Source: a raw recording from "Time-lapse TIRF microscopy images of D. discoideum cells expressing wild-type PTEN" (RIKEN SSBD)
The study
The authors use single-molecule TIRF imaging of PTEN, a PI(3,4,5)P3 phosphatase that shuttles between cytoplasm and plasma membrane, in living Dictyostelium discoideum. The set has one field each of wild-type PTEN and seven mutants (PTEN1 to PTEN7) with progressively less positive charge in the c-alpha-2 helix of the C2 domain, plus one 8-frame close-up.

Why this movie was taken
It is the wild-type field of that series. PTEN is HaloTag-fused and labelled with tetramethylrhodamine (grey). Cells were starved for 4 h, with cAMP pulses in the last 3 h, and overlaid with agarose; no stimulus, drug or gradient during imaging is recorded. TIRF shows only the glass-facing membrane: small spots within a cell are labelled molecules, and a spot can vanish by unbinding, blinking or bleaching. Spots outside cells are probably dye or debris. Single panel, 237 consecutive frames, 33 ms apart, 2.10 to 9.97 s; earlier frames are omitted because of a fading glow, a trace of which may remain. Listed scale 0.033 µm per pixel, unverified and perhaps twofold too small. Frames are smoothed and background-subtracted at fixed contrast, without bleaching correction. The bright top band and dark left margin are probably artefacts.

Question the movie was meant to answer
Where do wild-type PTEN molecules appear on the glass-facing membrane, how long do they stay, and do they move?

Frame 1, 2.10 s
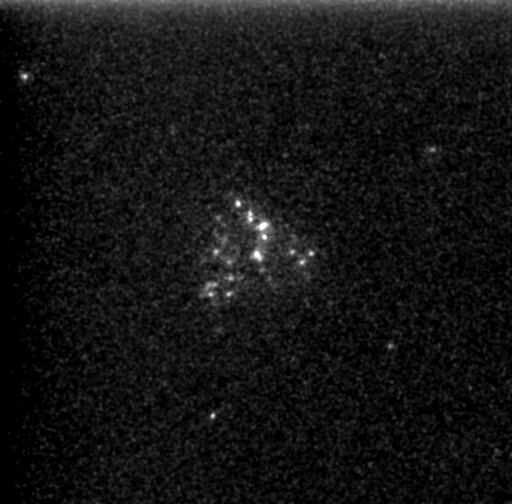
PTEN works on the inner face of the plasma membrane, removing the 3-phosphate from PI(3,4,5)P3 to give PI(4,5)P2 and so opposing PI3-kinase. From other work, it cycles between cytosol and membrane, held there by its N-terminal PI(4,5)P2-binding motif and its C2 domain, whose basic residues meet acidic lipids. Single stays in *Dictyostelium* range from about 0.2 s to several seconds (PMC6203803). In polarized cells it is enriched at the rear and sides, confining PIP3 to the front. These cells were starved and cAMP-pulsed, so they are probably chemotaxis-competent, but nothing is recorded as stimulating them now. The wild-type movie sets the baseline for mutants whose C2 helix carries less positive charge: where molecules bind, how long they stay, and whether they diffuse.

One cell's ventral membrane already carries bound PTEN: some fifteen to twenty spots crowd into a roughly triangular patch over faint haze, which may be cytosolic or fast-moving PTEN, or out-of-focus light. Binding is uneven. The brightest spots line up along one flank and into the interior, and several are large or elongated, probably overlapping molecules or small clusters. A single frame cannot show whether this flank is the rear, or which spots are mobile. The few isolated spots far from the cell are probably dye on the glass.

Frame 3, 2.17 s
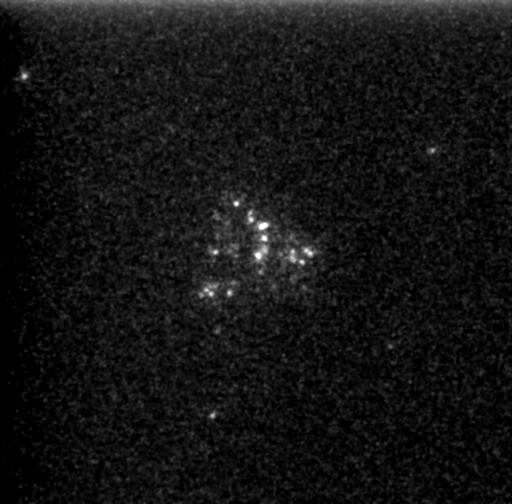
PTEN already shows a mix of steady and short-lived membrane signals within two frame intervals. The brightest molecules along the flank and in the interior stay lit and almost in place for 67 ms, so they are bound and moving little on this timescale. They may be slowed by lipids or protein partners, or be small clusters, whose pooled signal would hide the exchange of single molecules.

Elsewhere the pattern turns over. At the pointed corner of the cell a second spot appears beside an existing one by 2.13 s and is still there at 2.17 s, and another appears beside the large interior spot. Over the same interval, a spot near the lower corner brightens and then fades almost to the haze. Arrivals could be PTEN binding from the cytosol, sliding in from neighbouring membrane or recovering from a dark dye state; the fading could be unbinding, movement, blinking or bleaching. The cell's outline of bound PTEN is unchanged, as expected over so short a time.

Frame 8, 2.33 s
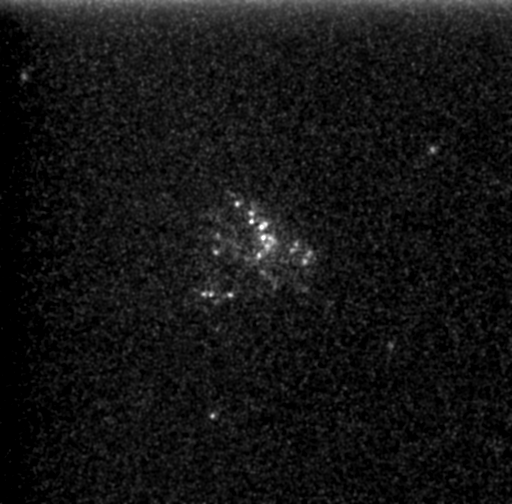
PTEN keeps exchanging at some sites while others hold their signal. The row along the flank stays lit nearly in place, so these sites have now lasted about 230 ms since the first frame. Long single stays are plausible: in *Dictyostelium*, most PTEN visits end within a few hundred milliseconds, but a minority last a second or more (PMC6203803). Some sites could instead be dye stuck to the glass beneath the cell, but spots within the cell wander on average nearly twice as far in 0.2 s as the isolated spots outside it, as molecules on a fluid membrane would.

The large interior spot drops to a smaller one by 2.23 s and keeps its place, supporting the idea that it held more than one labelled molecule. The lower-corner group thins to three spots by 2.23 s, and a fourth at its edge shows only at 2.30 s, consistent with a very brief visit or a blink. By 2.33 s new signal has gathered beside the interior part of the row, through binding, sliding in or dye recovery.

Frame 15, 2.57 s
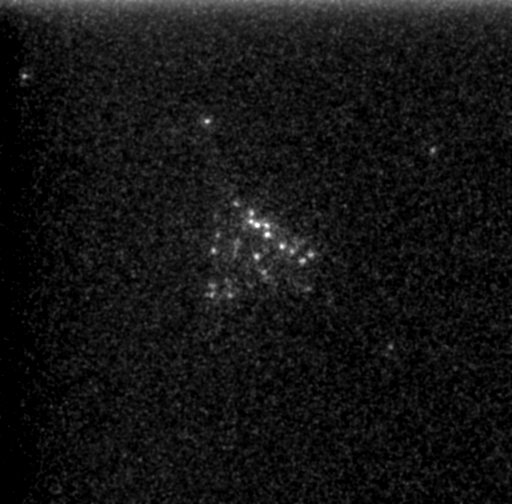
PTEN is now showing both quick turnover and slight lateral shifts at the longer-lived sites. The signal that had gathered beside the interior row breaks up into haze by 2.37 s. Those molecules were therefore probably bound only briefly or moving too fast to image as spots, although blinking is also possible.

Along the flank, several sites persist, but a tight bright pair resolves by 2.50 s into separate spots, and the spot just below it creeps slightly outward. This could be slow diffusion of bound PTEN, or one molecule leaving as another arrives nearby. If it is movement, dye fixed to the glass becomes less likely for those spots. A site farther along toward the pointed corner, faint until 2.53 s, is bright by 2.57 s, so bound PTEN still favours this flank.

One isolated spot outside the cell vanishes between 2.50 and 2.53 s, probably by bleaching or blinking, a reminder that abrupt loss alone does not prove unbinding.

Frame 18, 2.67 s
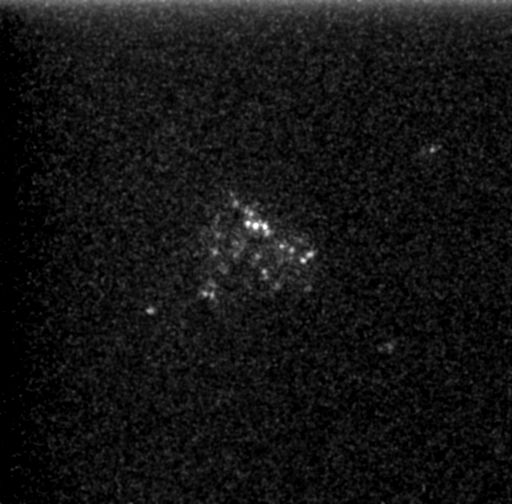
PTEN signal drops abruptly at some membrane sites while the flank keeps its bound molecules. The interior spot is at its brightest at 2.63 s, then falls to a faint remnant one frame later. If this is the spot that shrank earlier, it may again have lost a labelled molecule, but a dye gone briefly dark would look the same in one frame. At the lower corner, one molecule sharpens at 2.60 s and is gone by 2.63 s, while its neighbours stay. Unbinding would explain this loss, though blinking or bleaching would look the same.

Along the flank, three neighbouring sites hold their signal in almost the same place, apart from a slight separation of the former tight pair by 2.60 s. The site just below them dims. The paired sites at the pointed corner weaken, then brighten again by 2.67 s, through new binding, focus or dye fluctuation.

A new spot also appears on the glass beyond the lower corner, probably dye or debris, so sudden appearance alone does not prove PTEN binding.

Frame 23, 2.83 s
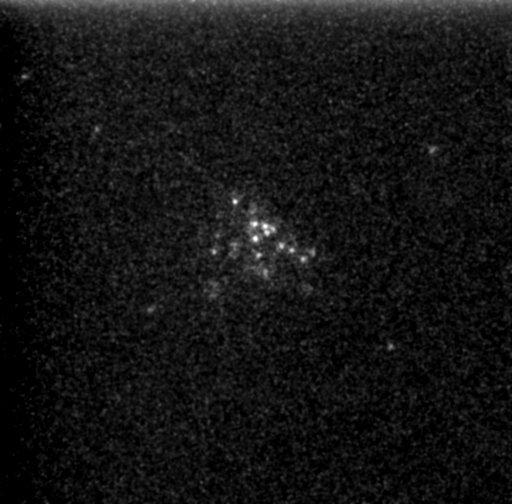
PTEN is exchanging at single sites while most of the flank stays occupied. In the bright row, the molecule at the end away from the pointed corner holds through 2.77 s and is gone at 2.80 s while its neighbours keep their places. Unbinding, blinking or bleaching could each explain so local a loss. Just inside the row, a faint signal at 2.80 s becomes a bright spot by 2.83 s, too far from the lost site to be an obvious slide, so it is probably a new arrival or a dye recovering. The deeper interior spot that had almost gone at 2.67 s is back by 2.70 s and bright again at 2.77 s, so its dip was probably a blink or a quick rebinding, not a lasting loss. Two molecules farther toward the pointed corner stay almost in place throughout, a stay of at least 160 ms.

The lower corner behaves differently: its paired spots weaken together and are only haze by 2.80 s. PTEN may have unbound there or become too mobile to resolve, or the membrane may have lifted slightly from the glass. The spot at the upper tip instead brightens in place, so bound PTEN now sits mostly along the flank and nearby interior. Whether that is the cell's rear is still unknown.

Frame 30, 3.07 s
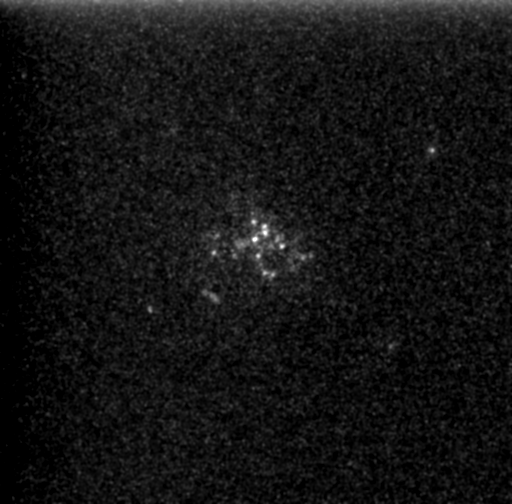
PTEN now splits into a stable core and a fast-changing periphery. Four neighbouring sites in the flank and just inside it stay lit and nearly in place through 3.07 s, so each has held signal for about 240 ms. Such small displacement suggests bound PTEN is slowed here by lipids or protein partners, though molecules could still be replacing one another at the same site.

At the upper tip, the bright signal briefly splits in two at 2.87 s, drops sharply by 2.90 s and is gone by 3.03 s, consistent with stepwise unbinding or dye loss. Toward the pointed corner, extra signal fills the row at 2.97 s, but most of it has faded by 3.07 s, leaving one clear spot and faint remnants.

At the lower corner, haze resolves into two spots at 3.00 s and then a short streak, either a pair or PTEN sliding during the exposure. Its return shows that the earlier loss there was temporary, whether through renewed binding, slower diffusion or closer contact with the glass.

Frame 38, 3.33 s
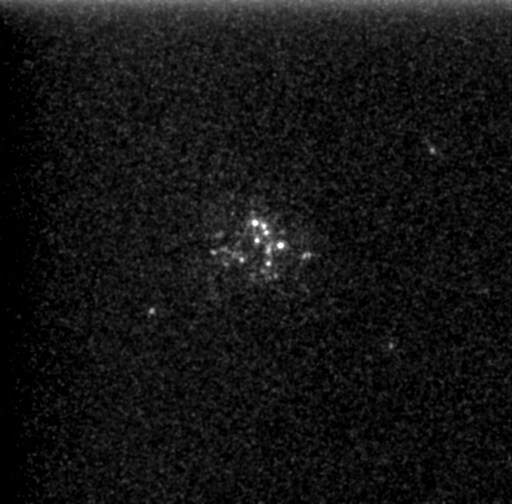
PTEN keeps its stable core while molecules around it come and go. Four neighbouring sites, in the flank and just inside it, are still lit almost in place, so they have now held signal for about 500 ms since 2.83 s. Long stays of slow molecules or repeated replacement at favoured sites would both fit. The uppermost of the four brightens by 3.17 s, and a fifth site, nearer the pointed corner, strengthens from 3.20 s to become one of the brightest by 3.33 s. More labelled PTEN has probably gathered there, though focus or dye fluctuation could contribute.

Elsewhere visits are shorter. One interior molecule is lost after 3.07 s. Another appears at 3.17 s on the side away from the flank, is bright at 3.20 s and then dims without moving far. At the lower corner, the streak tightens to one compact spot, brightest at 3.17 s and faded to haze by 3.27 s. One PTEN molecule there was probably slow enough to image for about 0.2 s before it unbound, sped up or went dark. Between that corner and the flank, a spot stands out at 3.33 s, either newly bound or slid in from nearby.

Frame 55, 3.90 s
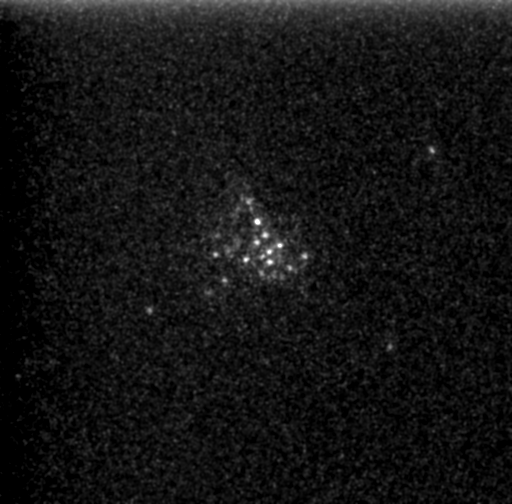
PTEN holds a slow, long-lived population on the ventral membrane while new signal appears around it. Three of the four core sites stay lit almost in place to 3.90 s, so they have now carried signal for about 1.1 s. That outlasts the commonest visits but is within the range for *Dictyostelium* PTEN, whose average stay was put at 1.7–4.6 s depending on PIP3 level (PMC6203803). A stable binding state is therefore a good explanation, with replacement at favoured sites as the alternative. Each site wanders at least twice as far in 0.2 s as the glass spots do, so dye stuck beneath the cell is unlikely. The fourth, beside the uppermost, is lost between 3.53 and 3.63 s by unbinding, movement or dye loss.

Just inside the flank, diffuse signal sharpens into a spot by 3.43 s and then holds, as if PTEN bound there or slowed down. An interior spot on the side away from the flank creeps toward it while staying bright. The isolated glass spots do not shift that way, so slow diffusion of bound PTEN is likely.

Beyond the patch on that same side, one spot is clear by 3.63 s and a fainter one follows. Faint signal also flickers past the upper tip. The membrane may be gaining contact with the glass there, though the outlying spots could be dye.

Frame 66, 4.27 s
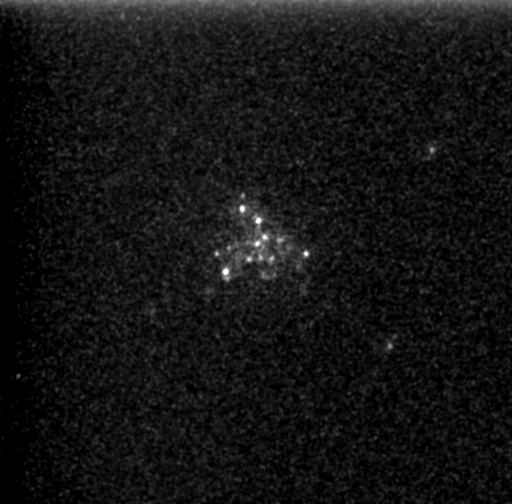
PTEN keeps turning over on the ventral membrane, and its brightest sites now lie nearer the edges of the patch. Three sites in the upper row stay lit almost in place for all 370 ms, but two strong interior signals below them break up between 4.03 and 4.10 s. Unbinding, a switch to faster diffusion or dye loss could explain this.

At the upper tip, PTEN signal goes from haze at 4.13 s to a bright spot one frame later, which has not moved by 4.27 s, as expected for a molecule binding and being held. On the side away from the flank, a very bright spot appears by 4.27 s just inward of a dimmer one that stays behind, which favours a separate arrival over a slide. The dimmer site's earlier persistence still leaves dye on the glass possible there.

One interior visit has both ends in view: a second spot appears beside its neighbour at 4.00 s, lasts through 4.23 s and is gone at 4.27 s, a stay of about 270 ms that dye loss could have cut short.

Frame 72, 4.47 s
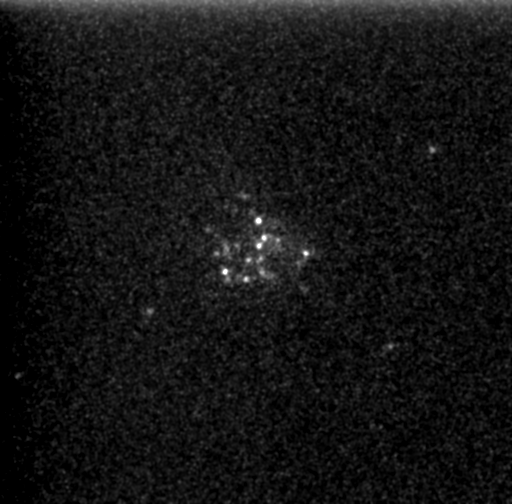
PTEN binds briefly at the patch edges while slower sites keep its core occupied. The upper-tip molecule, bright at 4.27 s, is dimmer at 4.30 s and gone by 4.33 s, so its visit since 4.17 s lasted only about 170 ms. Unbinding fits this short visit, but dye loss or a switch to fast diffusion would look the same.

On the lower edge, a faint spot appears at 4.30 s and is brighter by 4.40 s. It stays nearly in place to 4.47 s, probably PTEN newly bound and moving slowly, since no neighbouring spot is seen sliding into the site. The bright spot on the side away from the flank also stays lit nearly in place throughout.

In the interior, one of three neighbouring molecules is lost by 4.33 s while the other two stay. The three upper-row sites also persist, with only slight shifts in the lowest. Long-lived and short-lived signals therefore sit close together on the same membrane.

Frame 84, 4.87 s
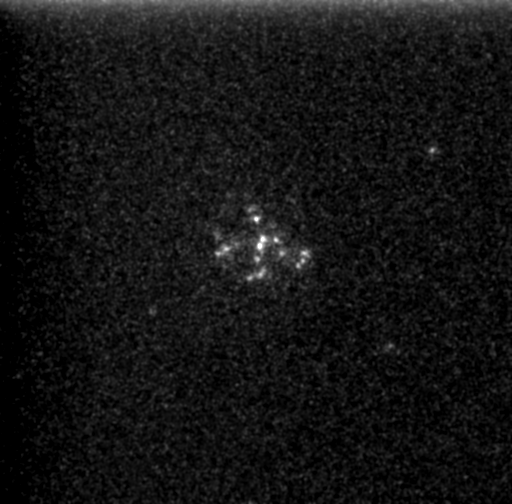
PTEN redistributes around the edges of the ventral membrane while the three upper-row sites stay lit almost in place for the full 400 ms. At one side corner, PTEN signal changes from a single bright spot through 4.67 s to dimmer neighbouring spots by 4.73 s and three by 4.87 s. New molecules probably bound or slid in beside it as it lost signal. Spots also become clearer between this corner and the core, so more slow PTEN may be held there.

Across the patch, the bright lower-edge molecule that was already present at 4.27 s creeps inward while staying lit through 4.83 s and is lost by 4.87 s, when a short streak lies farther up that side. Its signal lasted about 0.6 s. It could have unbound, gone dark or slid away, but overlapping arrivals would also make a streak.

One short visit has both ends in view: a spot beside that site is absent at 4.53 s, bright from 4.60 to 4.67 s and gone by 4.70 s. PTEN was therefore visible for about 100 ms, a minimum stay if bleaching or blinking ended it.

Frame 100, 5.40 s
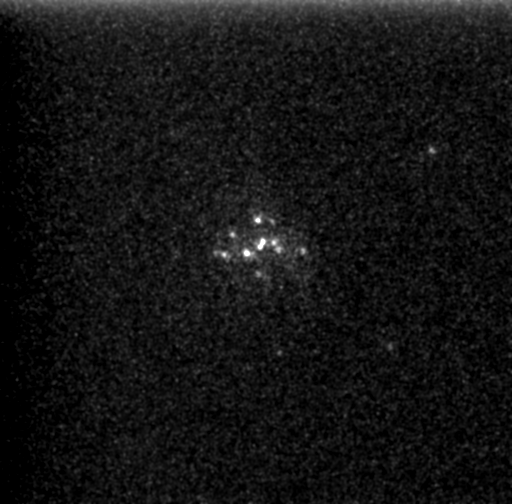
PTEN at two central sites draws closer together while a slow population around them keeps its signal. The two spots are distinct at 5.03 s, partly merge by 5.23 s and remain close at 5.40 s. The persistent glass spots show no matching shift, so slow lateral diffusion is likely, although exchange between overlapping molecules could also move the apparent centres. The site nearest the upper tip stays lit almost in place for all 530 ms.

Just inward, one interior molecule is lost between 5.03 and 5.13 s as a bright spot appears a short distance away. That spot then holds its place and is brighter by 5.40 s. It could be one PTEN molecule that slid and was then held, or a separate arrival.

The lower-edge streak fades to haze by 5.23 s, leaving one faint spot at 5.40 s, and the pointed corner thins from three spots to one. With no bleaching correction, these losses could reflect unbinding, faster diffusion, dye loss or weaker glass contact. On the opposite side, a spot bright at 5.40 s shows that new PTEN signal still appears.

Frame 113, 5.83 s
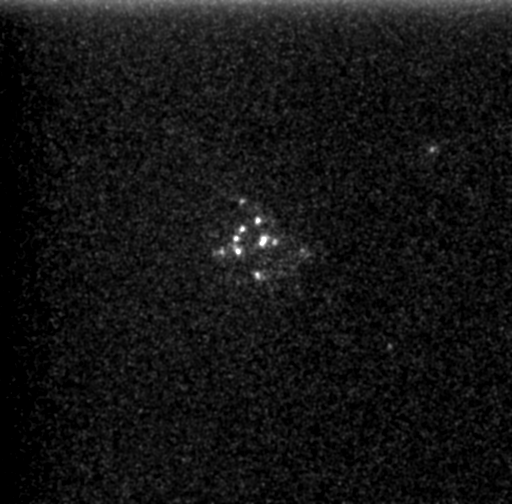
PTEN is being replaced at neighbouring membrane sites, which can look like sliding. On the side opposite the pointed corner, a second molecule appears just outward of the bright interior site at 5.70 s. Both are resolved through 5.77 s, and only the newcomer remains at 5.83 s. Because they coexist, the apparent outward shift is better explained by one arrival and one loss than by diffusion. The earlier molecule held its place from 5.40 to 5.77 s.

New PTEN signal also gathers just above: one spot is visible by 5.77 s and another by 5.83 s, when a fainter spot also appears beyond the upper tip. The lower-edge site is a weak streak at 5.47–5.53 s but a compact, bright spot by 5.83 s, consistent with PTEN slowing or newly binding.

Toward the pointed corner, one molecule is lost between 5.63 and 5.70 s, by unbinding or dye loss. The upper site and the central pair persist, the pair now barely resolved, so slow sites outlast this turnover.

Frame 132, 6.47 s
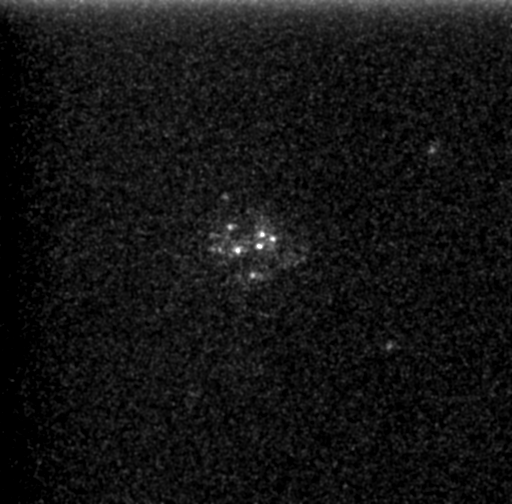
PTEN loses one of its longest-lived sites while two neighbours drift apart, so even the slow core is not fixed. The site nearest the upper tip is bright through 6.20 s and gone in the next frame. It is the uppermost site of the earlier core and had stayed lit without a break since 2.83 s, about 3.4 s. Steady brightness that ends in one abrupt step is what a single PTEN molecule would give, though bleaching would end it as abruptly as unbinding, and replacement at one spot is not excluded. The central pair, also two of the original core sites, is barely resolved at 5.83 s, becomes two clear spots by 6.04 s and widens further by 6.47 s, while the isolated glass spots stay put. Slow diffusion of bound PTEN fits this.

On the opposite side, the bright interior molecule holds for all 640 ms. Of the two signals above it, the lower one falls to haze between 6.17 and 6.27 s, and the other is lost after 6.37 s. A new spot lights up in one step at 6.34 s and persists nearby, probably a fresh arrival.

PTEN at the pointed corner thins to haze. A spot on the far side, well outside the patch, stands out from about 6.07 to 6.20 s and may be dye.

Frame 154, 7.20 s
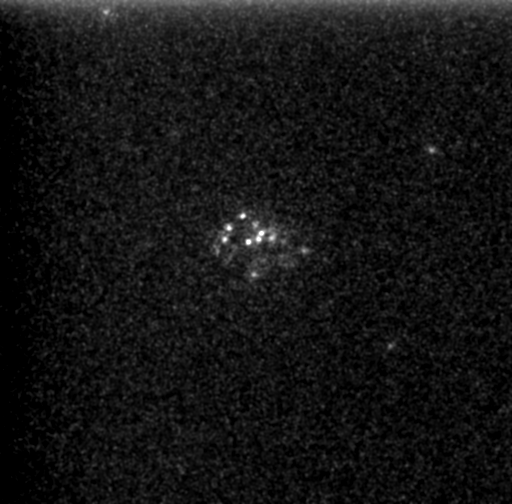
PTEN's slow central pair now closes up again, which fits a random walk of bound molecules better than steady drift. The two sites that widened by 6.47 s draw together in small steps and nearly touch at 7.20 s. Most of the shift is in the inner one, while its partner and the isolated glass spots hardly move, so a whole-cell shift is unlikely. Both sites have carried steady signal since 2.83 s, now more than 4 s, so these are probably two stably bound molecules wandering slowly.

On the side opposite the pointed corner, the bright interior molecule is lost between 6.67 and 6.70 s as another appears closer to the pair at 6.64 s. Both are lit together at 6.64 and 6.67 s, so this is a separate arrival and loss, not one molecule sliding across. The later spot then holds signal for 500 ms with little movement.

Nearer the edge, the spot that arrived at 6.34 s keeps its place through 7.20 s, a signal of about 860 ms. Two bright spots join that side and the upper edge between 7.07 and 7.20 s, and a weak one returns at the pointed corner, so labelled PTEN is still available to bind despite bleaching.

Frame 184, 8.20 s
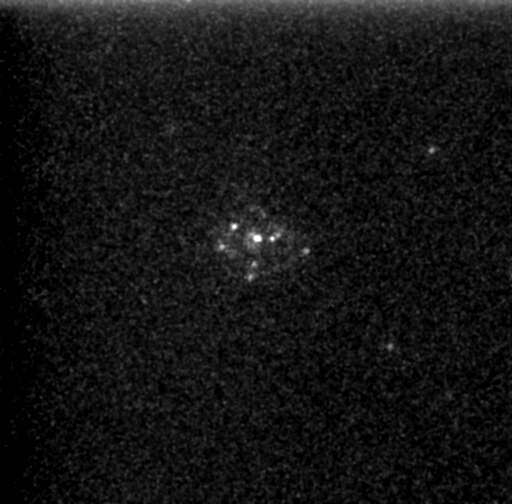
PTEN loses several slow sites over this second, leaving fewer bound molecules across the ventral membrane. The interior molecule beside the central pair is lit through 7.77 s and gone at 7.80 s, a signal of about 1.1 s since 6.64 s. The upper-tip site brightens and elongates at 7.54 s, as if a second molecule had joined it, and is lost within a frame or two of the interior one. Unbinding, faster diffusion or bleaching could explain either loss.

The central pair is no longer resolved from about 7.5 s. Its combined signal then drops by roughly a third between 7.87 and 7.94 s, leaving one spot, so one of the two molecules held since 2.83 s has probably unbound or bleached after about 5 s. The remaining spot is stronger again by 8.20 s, as if another molecule had come close. On the side opposite the pointed corner, the molecule that arrived at 6.34 s shifts slightly inward by 7.70 s and stays lit, while the isolated glass spots stay put, so slow diffusion is likely.

At 7.87 s, a brief line of signal links the centre to the lower edge and is mostly gone by 8.04 s, probably fast-moving PTEN or several short visits.

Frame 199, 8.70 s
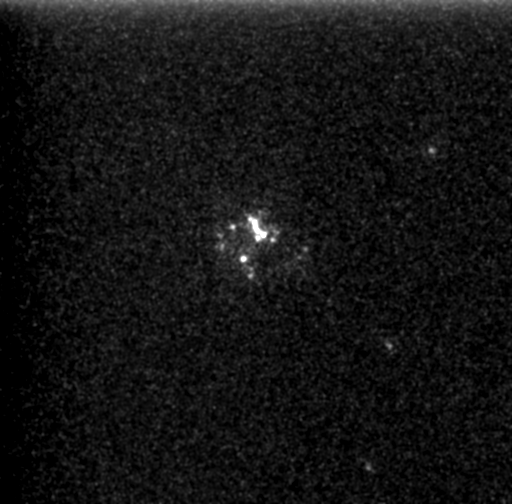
PTEN now accumulates locally, reversing the thinning seen up to 8.20 s. Beside the compact central signal, a second bright site is present by 8.30 s toward the upper tip. More spots are resolved around the two by 8.54 s, and by 8.70 s they merge into a bright, curved band, with more than twice the central signal of 8.17 s. Several labelled molecules have probably bound from the cytosol or slid in and been held close together.

Such crowding could be chance or a local patch of favourable lipid. In other *Dictyostelium* work, PTEN and PIP3 suppress each other, which can reinforce PTEN-rich membrane (PMC6203803), but PIP3 is not seen here. Closer local contact with the glass could also brighten the band. A general focus change is unlikely, because the long-lived spot on the side opposite the pointed corner keeps the same brightness and the isolated glass spots do not brighten.

Toward the lower edge, a faint signal at 8.44 s is bright one frame later and stays almost in place to 8.70 s, probably one more arrival held there.

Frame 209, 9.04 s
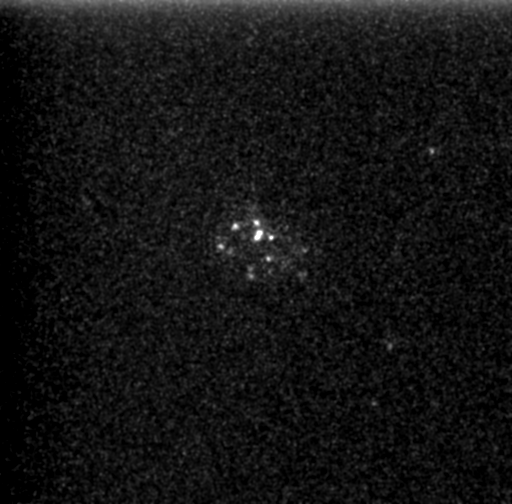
PTEN disperses from its local cluster almost as quickly as it gathered, so the crowding was temporary. The curved band stays bright through 8.80 s, separates into upper and lower parts by 8.87 s, and leaves one isolated molecule and a tight central pair by 9.04 s. Some molecules probably unbound, slid away or bleached. Sites on the side opposite the pointed corner hold or brighten over the same interval, so a general focus loss is unlikely. A lasting PTEN-rich domain is not supported, although a short-lived favourable patch remains possible.

The bright molecule that arrived toward the lower edge at 8.44–8.47 s is last clear at 8.74 s, a visible stay of about 300 ms. A spot lights up very near that site by 8.94 s and is lost after 8.97 s: another binding event or the same dye blinking. By 9.04 s a separate spot appears well along toward the pointed corner, probably a new arrival, though fast sliding is possible. The molecule beside the former band stays nearly in place throughout.

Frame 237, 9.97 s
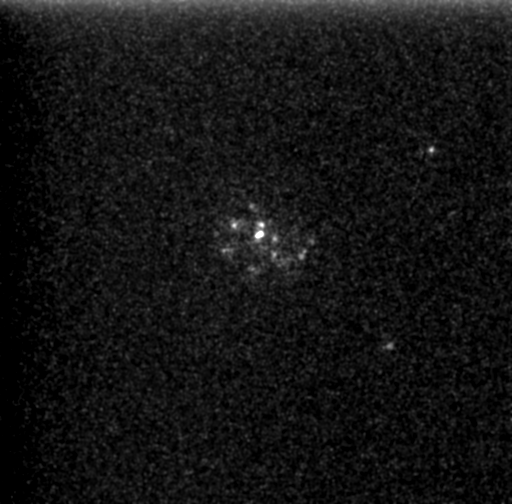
PTEN ends the movie in the same state of exchange: a few slow sites hold the centre while shorter-lived signals come and go around them. The tight central pair is elongated through 9.34 s, rounds up at 9.44–9.50 s and is elongated again by 9.77 s with no lasting drop in signal, as expected if two molecules stay close and wander past the optical limit. Its neighbour toward the upper tip stays visible and shifts slightly toward the pointed corner. The glass spots do not follow, so slow diffusion is likely.

On the opposite side, the site lit since 6.34 s is still present, so it has held signal for 3.6 s. It gains a close companion at 9.20 s and a differently placed one at 9.67 s, each gone by the next view, consistent with brief separate visits. The lower-edge pair fades by 9.20 s to weak flicker, while new spots light the pointed corner by 9.97 s.

Overall, wild-type PTEN shows visits of 100–300 ms beside sites that stay lit for three to five seconds while wandering slowly. Dye loss and possible replacement prevent reading these as true binding times, and no lasting rear enrichment is established.

